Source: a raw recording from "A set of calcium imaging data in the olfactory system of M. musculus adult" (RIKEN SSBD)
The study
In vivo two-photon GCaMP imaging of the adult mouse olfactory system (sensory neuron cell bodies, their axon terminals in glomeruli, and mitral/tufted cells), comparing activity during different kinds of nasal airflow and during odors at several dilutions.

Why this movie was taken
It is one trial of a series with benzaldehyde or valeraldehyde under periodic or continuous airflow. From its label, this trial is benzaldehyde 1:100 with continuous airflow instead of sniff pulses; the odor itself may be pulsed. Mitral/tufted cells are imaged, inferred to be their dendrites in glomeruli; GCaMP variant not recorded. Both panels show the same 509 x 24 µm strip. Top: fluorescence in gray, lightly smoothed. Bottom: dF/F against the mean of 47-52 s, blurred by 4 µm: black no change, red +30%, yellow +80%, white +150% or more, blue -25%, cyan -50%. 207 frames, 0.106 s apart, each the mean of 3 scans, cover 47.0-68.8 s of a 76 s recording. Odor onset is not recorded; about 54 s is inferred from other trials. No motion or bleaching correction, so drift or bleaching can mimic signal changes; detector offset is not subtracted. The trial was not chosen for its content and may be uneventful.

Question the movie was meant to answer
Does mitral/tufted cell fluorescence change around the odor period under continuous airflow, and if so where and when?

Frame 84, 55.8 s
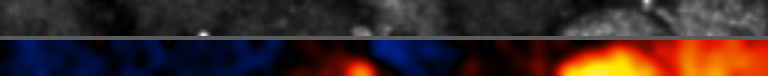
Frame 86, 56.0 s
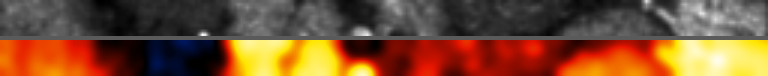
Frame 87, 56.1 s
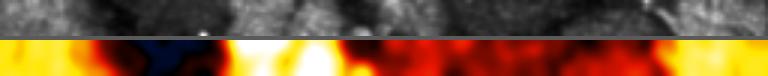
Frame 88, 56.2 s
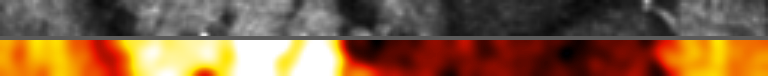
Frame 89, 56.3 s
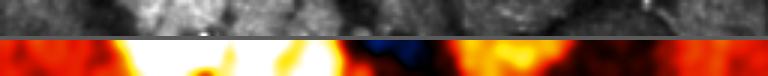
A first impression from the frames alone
A fixed, spatially non-monotonic sequence fills almost the whole 0.6 s cycle. SEEN: each beat runs dome, end (+0.1 s), opposite end (+0.2 s), late patch (+0.35 s), dim glomerulus (+0.5 s), repeating the order of first recruitment until 61.3-61.7 s. The order jumps back and forth along the strip, and the last glomerulus peaks just before the first fires again. The late patch was slightly below its mean when the dome had already fired, so its first delay is an onset delay and not only slow GCaMP. INFERENCE: the lags could encode odor through receptor sensitivity or epithelial position, or arise from slow intraglomerular triggering. No airflow pulsing should be present, so odor pulses are the likely clock.

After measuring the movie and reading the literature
Smell relay stations fire in fixed order
During a 6-second rhythmic smell stimulus, five patches of one mouse's smell centre lit up one after another in the same order on all 20 beats of two identical trials, with the last patch nearly half a second behind the first.

Glomeruli of the mouse olfactory bulb fire at different moments in a sniff. Here air flowed continuously, yet fluorescence beat during benzaldehyde. The first reader claimed a fixed order that jumps along the strip and fills almost the whole cycle.

What is missing comes first. No valve, odor or airflow trace exists, one concentration and one pulse period were used, and sensory terminals were not imaged. The cause of the delays therefore cannot be tested, and everything below concerns five structures in one strip.

The order is seen on 20 of 20 beats in two identical trials. Behind the dome come the end glomerulus at 59-71 ms, the opposite end at 189-199, the late patch at 344-356 and the dim glomerulus at 461-470. The end-dome step is shorter than one frame. The timing is not rigid: on the first beat the dome is early and dim late, a small blob changes place, and the longest lags shrink through the train.

Slow indicator kinetics cannot make the long lags. One exponential filter delays this rhythm by at most 150 ms, and the late patch is still flat when the dome has risen. Correcting for decay does move the opposite end by about 30 ms. Scan averaging blurs all structures alike, and motion is about 1 um at most.

The clock belongs to the odor period: four of four continuous trials have no 0.6 s rhythm beforehand, while two of two periodic trials do. Pulsed odor is the simplest drive (inference). Pressure pulses may contribute, since two airflow-sensitive regions beat weakly in valeraldehyde with a mutual lag near their air-alone one. They do not readily explain dim, which barely follows air.

The sequence differs with odorant. The dome leads the end in both benzaldehyde trials but not in the two valeraldehyde continuous trials. This fits odor-dependent timing; it does not show that the animal reads it, or whether receptor or position sets it.

When the drive stops, dim makes three more peaks about 0.5 s apart in both trials, hinting at local circuit activity. I looked for a standing rhythm and did not find one: its spontaneous bursts are irregular in all six movies, and 0.6 s fits the after-beats only moderately worse. A fading after-discharge is all that is shown.

Glomerulus- and odor-specific latencies are well known. The nearest opened paper, PMC6397951, reports about 150 ms; the 460 ms span held across a pulse train is what remains. The probable source paper concerns phase coding and may plot it, but could not be opened. I rate this a clean new case of a known kind.

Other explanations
1) Airflow or pressure pulses accompany the odor pulses: about 25% as a contributor, under 10% alone. For: in both valeraldehyde continuous trials the airflow-sensitive opposite-end and central regions beat during odor at roughly half and a third of their periodic-airflow amplitude, mutual lag -29 and +1 ms against about -44 in air alone. Against: dim has almost no air response but the largest benzaldehyde beat; end shifts about 140 ms against opposite end from air to benzaldehyde. Air order against benzaldehyde order rho 0.6, p 0.21, n=6: undecided.
2) Indicator kinetics alone, under 5%: a single-pole filter delays at most 150 ms (mathematics), and onsets are themselves delayed. It may alter the opposite end's lag by about 30 ms.
3) Receptor sensitivity or epithelial position alone, about 40%: untested here; does not by itself give dim's after-beats.
4) Scan order, motion, splicing, averaging, under 2%: each ~28 Hz strip scan takes about 36 ms and order ignores position; motion is at most about 1 um; averaging 3 scans blurs by 0.1 s but treats all structures alike.
5) Dim leads the next pulse rather than lagging the last, under 5%: its first rise follows the dome's first by about 0.6 s and it answers after the dome's last.

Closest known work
Nearest opened: PMC6397951 (passages read): onset latency in juxtaglomerular cells depends on the glomerulus or glomerulus-odor pair, over about 150 ms. Same: glomerulus-specific delay. Left as new: a 460 ms span in dendritic glomerular signals, held over a 0.6 s train in continuous flow.
PMC12236928 (passages read): glomerular latency ranks swap between methyl valerate and benzaldehyde. Same: odor-specific order.
PMC6597857 (passages read): M/T latencies under 0.25 Hz artificial inhalation are more diverse than sensory input. Differs: inhalation, not pulses in continuous flow.
PMC8059884 (passages read): glutamate onto M/T tufts varies in latency by glomerulus and odor; awake median range 27 ms. Differs: far narrower.
PMC9145232 (passages read): M/T coupling to odor pulses up to 20 Hz. Differs: single-cell electrophysiology.
PMC8127944 (passages read): M/T imaging in plumes; no fixed order in passages seen.
Iwata et al. 2017: not opened; it may contain all of this.

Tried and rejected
Rejected as full accounts: indicator lag, motion, duplicated frames, clipping. Neither position (rho -0.5, p 0.39) nor beat amplitude (rho 0.6, p 0.28) predicts lag, n=5, too few to exclude either. Air-order prediction undecided. Weakened after re-testing: a free-running 0.5 s oscillator in dim. My earlier '3-4 after-beats' is corrected to 3, and the earlier reading that late and dim lags shorten is narrowed, because the dome's early first beat supplies part. In trial 33 the dome also shows small bumps after its last beat, with little correlation to dim's; trial 34 has none above threshold.

